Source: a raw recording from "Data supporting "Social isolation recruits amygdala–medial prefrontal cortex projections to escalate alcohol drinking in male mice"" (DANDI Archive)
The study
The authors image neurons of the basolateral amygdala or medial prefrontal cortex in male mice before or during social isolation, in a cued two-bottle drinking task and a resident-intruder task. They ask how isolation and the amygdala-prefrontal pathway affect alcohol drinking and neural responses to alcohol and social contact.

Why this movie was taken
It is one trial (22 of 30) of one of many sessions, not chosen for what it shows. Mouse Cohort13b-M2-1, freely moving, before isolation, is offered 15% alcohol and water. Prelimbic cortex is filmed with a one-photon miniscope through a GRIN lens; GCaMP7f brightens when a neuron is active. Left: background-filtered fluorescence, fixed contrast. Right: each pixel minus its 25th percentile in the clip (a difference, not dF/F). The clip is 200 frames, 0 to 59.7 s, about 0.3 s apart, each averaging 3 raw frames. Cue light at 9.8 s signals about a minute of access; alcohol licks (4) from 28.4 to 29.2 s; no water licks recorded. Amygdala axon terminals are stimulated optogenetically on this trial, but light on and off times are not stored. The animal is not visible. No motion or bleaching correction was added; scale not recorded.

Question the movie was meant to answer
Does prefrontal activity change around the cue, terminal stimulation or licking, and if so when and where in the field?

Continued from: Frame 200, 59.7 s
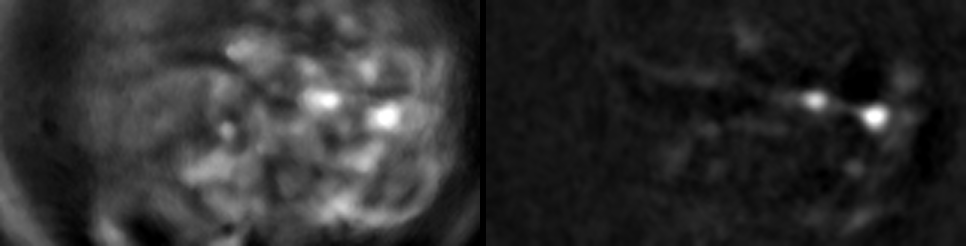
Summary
Prelimbic pyramidal neurons integrate inputs, including excitation from the amygdala, while local interneurons limit how many fire at once; in mouse slices the same amygdala axons drive both direct excitation and feed-forward inhibition (PMC9803354). GCaMP7f reports the calcium that firing brings in. Throughout this trial, small, changing sets of neurons were active against a mostly quiet population. Before the cue, activity passed between cells, ending with a strong burst at 7.2 s. After the cue (9.8 s), one compact body fired briefly and a soma beside the 7.2 s cell burst from 12.3 s, peaking at 13.5 s. Activity then thinned from four or five active bodies to about one at 24 to 30 s, a lull that spanned licking (28.4 to 29.2 s), and rebuilt to three or four afterwards. Two somata were strongly active together around 32 to 34 s, several cells began around 40 to 41.5 s, and one of the 33 s pair returned to dominate from about 50 to 54.6 s before its neighbour burst from 57.6 s. Several cells fired more than once. Brain motion complicated several intervals, especially 27 to 29 s.

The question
Partly. Neither cue nor licking was followed by broad, immediate recruitment. Counting clear onsets by one threshold, three fell in the 3 s after the cue and two in the 3 s after the first lick, against an average of about three; across the clip, onsets were no more bunched in 3 s bins than random timing would give. The 10.5 s body and the burst from 12.3 s follow the cue, but comparable bursts precede it. Within the lick bout, the 28.8 s spot is weak and motion-affected. The strong pair at 31.8 to 33.9 s, in the upper and central parts of the cell cluster, comes over 2 s after the last lick, so a delayed alcohol response remains possible, but one of the two had fired weakly at 14 s and the other fired again after 49 s, which suits turnover. In a sucrose recording of the same mouse without stimulation, several neurons became active together during and after a 7 s bout, so broader recruitment can be seen in this animal; that bout was far longer than these four licks. Terminal stimulation cannot be assessed without light times. Dark patches track motion or filtering, so inhibition is unresolved. One trial cannot establish single-cell tuning.

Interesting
First, activity returned to the same places. At least six sites were active twice, 17 to 43 s apart, including the leader of 5 s (again at 48 s), the 7.2 s cell (34 s) and the second soma of 33 s, which had two prolonged episodes. This suggests a limited pool of excitable cells, or a recurring input. I am confident of the locations, less of identity, since cells can overlap in one-photon images. Motion-corrected source extraction across trials would test it.

Second, after peaking, some neurons lost half their signal in just over a second (the 23.1 s soma), others only after 4 to 6 s. This could mean persistent firing in some cells, or differences in calcium handling or indicator level. The contrast is clear; its cause is not. Spike inference, or recordings from identified cell types, could separate these.

Third, the lull before and during drinking could reflect suppression as the mouse approaches the spout, through feed-forward inhibition or a change of state, or simply chance and motion. Confidence is low from one trial. Aligning active-cell counts to licks across trials, with and without stimulation, would show whether it recurs.

